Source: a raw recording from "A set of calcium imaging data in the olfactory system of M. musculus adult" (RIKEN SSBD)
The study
In vivo two-photon GCaMP imaging (Olympus FV1000) of the adult mouse olfactory system, from sensory neurons to mitral/tufted cells, comparing activity during nasal airflow and during odors at several dilutions.

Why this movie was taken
It is one trial of a series that also includes increases in nasal airflow. Here the odor is amyl acetate 1:2000 (inferred from the file label). The tissue is olfactory bulb glomeruli, with signal probably from mitral/tufted cell dendrites (inferred); GCaMP variant not recorded. Artificial sniffing is inferred, one cycle per 0.6 s. Stimulus times are not recorded; onset near 43 s is inferred from other trials, and the offset is unknown. Both panels show the same 481 x 24 µm strip, 0.66 µm per pixel, enlarged 3x. Top: gray fluorescence, fixed contrast, lightly smoothed. Bottom: dF/F against the mean of 36-41 s, blurred 4 µm: black no change, red +30%, yellow +80%, white +150% or more, blue -25%, cyan -50%. 256 frames, 0.109 s apart, each the mean of 3 scans, cover 36.0-63.9 s of a 70 s recording. Motion and bleaching are not corrected. The trial was not chosen for its content and may be uneventful.

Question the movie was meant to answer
Does fluorescence in this strip change around the odor period or with the sniff cycle, and if so where, when and in which direction?

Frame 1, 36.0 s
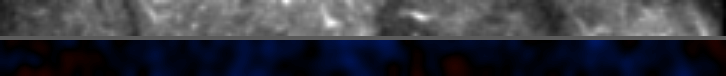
The strip crosses several olfactory bulb glomeruli, the neuropil balls where axons of sensory neurons sharing one odorant receptor synapse onto mitral and tufted cell dendrites. GCaMP, probably in those dendrites, brightens when calcium enters during synaptic drive and spiking. Three darker gaps divide the fluorescent neuropil into about four territories, some perhaps holding more than one glomerulus. The gaps are probably periglomerular cell layers or vessels, and the bright flecks and short strands within and beside the neuropil may be thicker dendrites.

In other work, each inhalation can excite these circuits through odor, and through airflow alone because many sensory neurons are mechanosensitive; periglomerular and short-axon cells inhibit in return. Amyl acetate should therefore drive some glomeruli and leave others silent or suppressed, perhaps in step with the 0.6 s artificial sniff.

For now the dendrites are near rest, about 7 s before the inferred odor onset. Calcium signal sits slightly below the 36–41 s mean across most territories, with a few small patches slightly above it, and no glomerulus stands out as a whole unit. The shallow, widespread dip could be a trough between sniffs, slow drift or a small focus shift; one frame cannot separate these.

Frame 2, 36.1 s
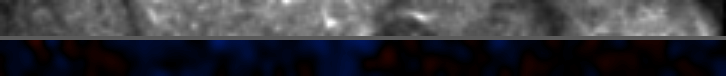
The right-hand glomeruli are the first to leave the shallow dip, while the large middle-left territory remains low. Over this tenth of a second the average signal of the right-hand tufts climbs from about 5% below the 36–41 s mean to about 1% above it. The rise is still patchy, and no glomerulus switches on strongly, but afferent drive would be expected to lift a shared dendritic tuft more or less together, and the territory average does move.

The tissue shifts sideways by only a few tenths of a micrometer, too little to change the average of a whole territory by several percent; photon noise accounts for the fine mottling. A movement in depth is not excluded. A weak sniff-linked rise in calcium on the right is therefore possible, but 0.1 s is only about a sixth of the 0.6 s cycle. It would have to recur at that interval in the same glomeruli to be convincing.

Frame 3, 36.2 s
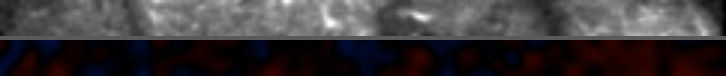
The dendrites at the right end of the strip now carry slightly more calcium signal than their 36–41 s mean, and for the first time most of one territory moves together. Its scattered patches have merged into a faint, nearly continuous rise, well under 30%. The large middle-left territory follows: its dip has mostly gone, leaving signal near or just above the mean, with a low patch remaining by the gap on its right. The leftmost territory stays mixed.

This recovery over about 0.2 s, wide and well before the inferred odor onset, would fit weak airflow-driven input at an inhalation, with the right-hand glomeruli leading or responding more strongly. The shared change in a tuft makes that somewhat more plausible than photon noise alone. However, the bright strand between the middle and right-hand gaps also changes shape again, so a small focus shift could brighten the neuropil equally well. A fall and a second rise about 0.6 s later would favor the sniff.

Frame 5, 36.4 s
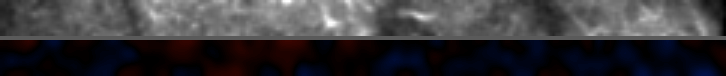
The right-hand dendritic tufts do not hold their slight rise: from about 6% above the mean at 36.2 s they fall through 2% at 36.3 s to about 2% below it now. The large middle-left territory moves on a later schedule, reaching about 4% at 36.3 s and only beginning to fade, while the territory between the middle and right-hand gaps stays slightly low.

The middle-left tufts thus peak about 0.1 s after the right-hand ones, as airflow drive could produce, because dendrites and glomeruli differ in inhalation-linked timing in other work (PMC6597857). A full rise and reversal within 0.2 s would be quick for a large isolated GCaMP transient, but a ripple of a few percent riding on steady calcium is easier to produce. The strand beside the middle gap thins and dims, so some movement in depth may contribute. A repeat near 36.8 s, again with the right-hand side first, would favor the sniff.

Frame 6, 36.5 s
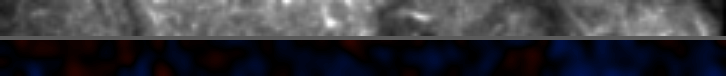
The tufts swing back below their mean calcium signal, the right-hand ones first. The right-hand territory is about 4% low, including its edge along the right-hand gap, while the large middle-left territory has lost its weak rise and is now just under the 36–41 s mean. The leftmost territory stays mixed, and a small patch just left of the right-hand gap is slightly high, so the fall is not shared by all the dendrites.

A shallow, widespread dip was also present at 36.0 s, so its return nearly one 0.6 s cycle later could be a second trough between sniffs, with weak airflow drive in between. One repeat at this amplitude is not enough to show it, though. The strand beside the middle gap dims a little further, so tissue moving through focus could contribute. Inhibition is not needed to explain the fall. A shared recovery over the next 0.2 s would support a cycle, whether neural or mechanical.

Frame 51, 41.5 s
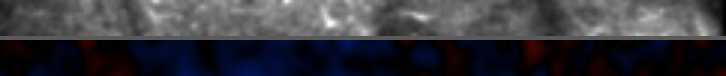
The glomeruli are still without odor about 1.5 s before the inferred onset, but their dendrites pulse with the sniff. Through the baseline the large middle-left and right-hand territories rise and fall every 0.6 s by about 3–4% to either side of their mean, while the leftmost territory barely follows. No territory is persistently raised or suppressed as a whole.

The right-hand tufts lead by about 0.1 s on average. In the last cycle they show a weak rise at 41.0 s and the middle-left ones at 41.1–41.3 s, before falling to about 5% low now. The same order appeared at 36.2–36.3 s, eight sniffs earlier. Weak airflow drive with different timing in each glomerulus is now the best explanation, since chance would not repeat so regularly and sideways movement locked to the sniff is only a few hundredths of a micrometer. Movement in depth remains possible, though it should also modulate the leftmost territory.

A patch around the strand beside the middle gap stays slightly low over this last cycle, probably from slow focus drift rather than inhibition.

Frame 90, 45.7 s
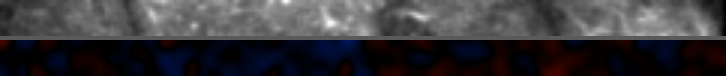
The dendrites in and around the middle gap brighten briefly soon after the inferred odor onset. From about 44.0 s the signal rises over a patch some 20–30 µm wide centered on the dendrite-like strand, reaches about 20% above baseline at 44.3–44.8 s and is gone by 45.7 s. The right-hand gap also brightens. During the same sniff the large middle-left territory stays low from 43.8 to 44.5 s, so one of its regular peaks, expected near 44.15 s, is almost lost, and the right-hand tufts rise late.

This would fit a short amyl acetate excitation of a few dendrites, with brief inhibition of neighboring tufts by periglomerular or short-axon cells. The tissue shifts sideways by less than half a micrometer, but a small movement in depth as odor starts could also brighten gaps and dim bright neuropil, so the cause is not settled.

No whole tuft holds a rise, so most of these glomeruli receive little effective input at 1:2000. The sniff rhythm resumes by 44.7 s: the right-hand tufts rise at 45.2 s, the middle-left ones at 45.3–45.5 s, and both are near or below the mean now.

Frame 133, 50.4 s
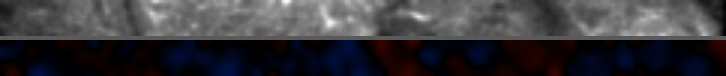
The large glomerular tufts still show no sustained amyl acetate response about 7.4 s after the inferred odor onset. No dendritic tuft is lifted or suppressed as a unit, so a slow or late response is becoming less likely, unless the odor came later than inferred.

The sniff rhythm persists without growth, still about 3% to either side in the large middle-left territory. There the signal is low at 49.9–50.0 s, slightly raised at 50.1–50.2 s and low again by 50.4 s, about eight 0.6 s cycles after the rise at 45.3–45.5 s. The right-hand tufts rise only weakly in this cycle, at 50.0–50.1 s, but over the whole interval they still lead by about 0.1 s, which supports different timing in the two territories.

Signal has stayed about 5% high in and beside the middle and right-hand gaps since 44 s, while a patch of neuropil just left of the middle gap stays low through most of the cycle. The gap borders may hold a few weakly driven dendrites, but opposite changes across this border could equally reflect slow tissue displacement or focus drift.

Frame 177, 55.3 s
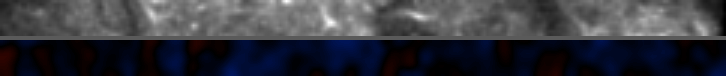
The large glomerular tufts still show no sustained amyl acetate response about 12.3 s after the inferred odor onset. No dendritic tuft holds a rise or suppression through a whole sniff cycle, so at this dilution these glomeruli probably receive little effective odor input, unless the onset is mistimed.

The sniff rhythm continues: the large middle-left territory is about 7% low at 54.7 s, at or just above its mean at 54.9–55.0 s and about 5% low again by 55.3 s, one 0.6 s cycle later. That peak falls eight cycles after the one near 50.15 s. The troughs look broad, but quick recovery argues against lasting inhibition, although the average of this territory has slipped by about 2% since 50 s.

The earliest rise, at 54.8 s, includes the right-hand tufts, the borders of the middle and right-hand gaps, and the strand. The unequal signal around the right-hand gap may include tissue movement. However, sideways movement locked to the sniff is far too small to change whole territories by several percent, and the leftmost territory stays nearly unmodulated, so airflow drive explains the tuft rhythm better. Movement in depth remains possible.

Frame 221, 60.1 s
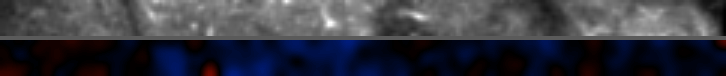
The large middle-left dendrites dim, and one small structure among them brightens. Over about 1.4 s from 56.3 s that territory falls to about 6–7% below baseline, and it stays low through each sniff. Its 0.6 s rhythm continues, but weaker. The middle and right-hand gaps lose their raised signal at the same time, while the leftmost territory scarcely changes. So abrupt a fall is not ordinary bleaching. The airflow response in a companion trial of this strip also ends near 56 s, so this may be the stimulus offset, with reduced excitation or mild inhibition afterwards; a focus shift remains possible.

A compact spot, about 5 µm across in the visible neuropil, lies in the left part of that territory at the strip's edge. It brightens from about 56 s, peaks near 57.0 s, partly fades, peaks again at 59–59.6 s at about 40%, and is fading at 60.1 s. Two rises over four seconds could be calcium in one dendrite, or a periglomerular cell if labelled, but a bright structure drifting in and out of focus would look similar. Its confinement argues against shared odor input.

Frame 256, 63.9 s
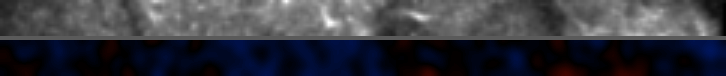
The glomeruli end the recording without a sustained amyl acetate response, about 21 s after the inferred odor onset: no tuft holds a rise. The compact spot in the large middle-left territory was back at the surrounding level by about 62 s, so its brightening was transient. A neighboring fleck is also fainter, but it had dimmed while the spot was brightening, so it does not help decide between focus drift and calcium clearing.

The middle-left territory recovers slightly, to about 5% below baseline near 60.5 s, then sinks again to about 9% below from 62.5 s, deepest near 63.0 s. The equally bright right-hand tufts fall much less, and the leftmost territory hardly at all. Bleaching should not act in such steps or so selectively, leaving reduced drive, mild inhibition or focus drift.

The sniff rhythm survives. In the last cycle the right-hand tufts sink at 63.6–63.7 s and recover at 63.8–63.9 s, seven 0.6 s cycles after the rise at 59.6–59.7 s, and the middle-left dendrites follow a little later. Airflow-driven calcium remains the better explanation of this rhythm, though movement in depth is not excluded.

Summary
In each glomerulus, olfactory sensory neuron axons excite mitral and tufted cell dendrites, while local interneurons limit that drive. GCaMP, probably in those dendrites, reports the resulting calcium. In other work, airflow alone can also entrain mitral and tufted cells (PMC3027679).

Here the large tufts mainly pulsed with the sniff. From 36.0 s to the end, the middle-left and right-hand territories rose and fell every 0.6 s by about 2–4% to either side of their mean, the right-hand one about 0.1 s earlier; the leftmost territory barely followed.

No large tuft switched on around the inferred odor onset near 43 s or later. From 44.0 to 45.7 s, however, a small patch around the strand beside the middle gap brightened by about 20%, while the middle-left tufts almost lost one sniff peak. The middle and right-hand gaps then stayed about 5% high until about 56 s. From 56.3 s the middle-left territory fell to 6–7% below baseline within 1.4 s, recovered slightly, and sank to about 9% below by 62.6 s. One compact spot in that territory brightened by up to about 40% between 56 and 62 s, in two waves.

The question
Yes, but only weakly. With the sniff, calcium signal clearly rises and falls in the middle-left and right-hand tufts, before and after 43 s and without odor-linked growth. The rhythm is strongest in the territories that respond to increased airflow in the companion trial, not along sharp image edges, and sniff-locked sideways movement is only hundredths of a micrometer. Airflow drive is therefore likelier than movement, although movement in depth is not excluded.

Around the odor period there is a brief local rise at 44.0–45.7 s, a lost middle-left peak near 44.15 s, slightly raised gap borders until about 56 s, and a middle-left dip afterwards. In the companion trial the same strip brightens by 30–40% between about 43.5 and 56 s, so a strong response would have been seen here. The timing suggests stimulus-linked changes, but one trial without valve times cannot prove it, and focus shifts could contribute.

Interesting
1. The middle-left dendrites dim from 56.3 s, close to when the companion airflow response ends, and dim again near 62 s, while the leftmost territory hardly changes. Bleaching does not fit. Reduced drive or inhibition at odor offset would, as would a focus shift; some neurons around glomeruli respond at odor offset in other work (PMC3578271). I am confident of the dimming, not its cause. Repeated trials with logged valve times, blank air and a calcium-insensitive red marker would separate these.

2. The right-hand tufts lead the middle-left ones by about 0.1 s in every part of this recording and in the companion trial. This suggests different sniff timing in different glomeruli. I am confident of the lag, less so that it is neural. Varying the sniff rate and blocking nasal flow would test it.

3. At 44 s, a patch around the strand brightened while the middle-left tufts skipped a beat, the weakest sniff peak before 56 s. Brief odor excitation with inhibition of neighboring tufts would explain both, but so could a small jolt in depth. My confidence in a neural cause is low to moderate. Repeats against blank air, with fast volumetric imaging, would settle it and also show whether the compact spot is active or drifting into focus; a similar spot appeared in another territory after 57 s in the companion trial.

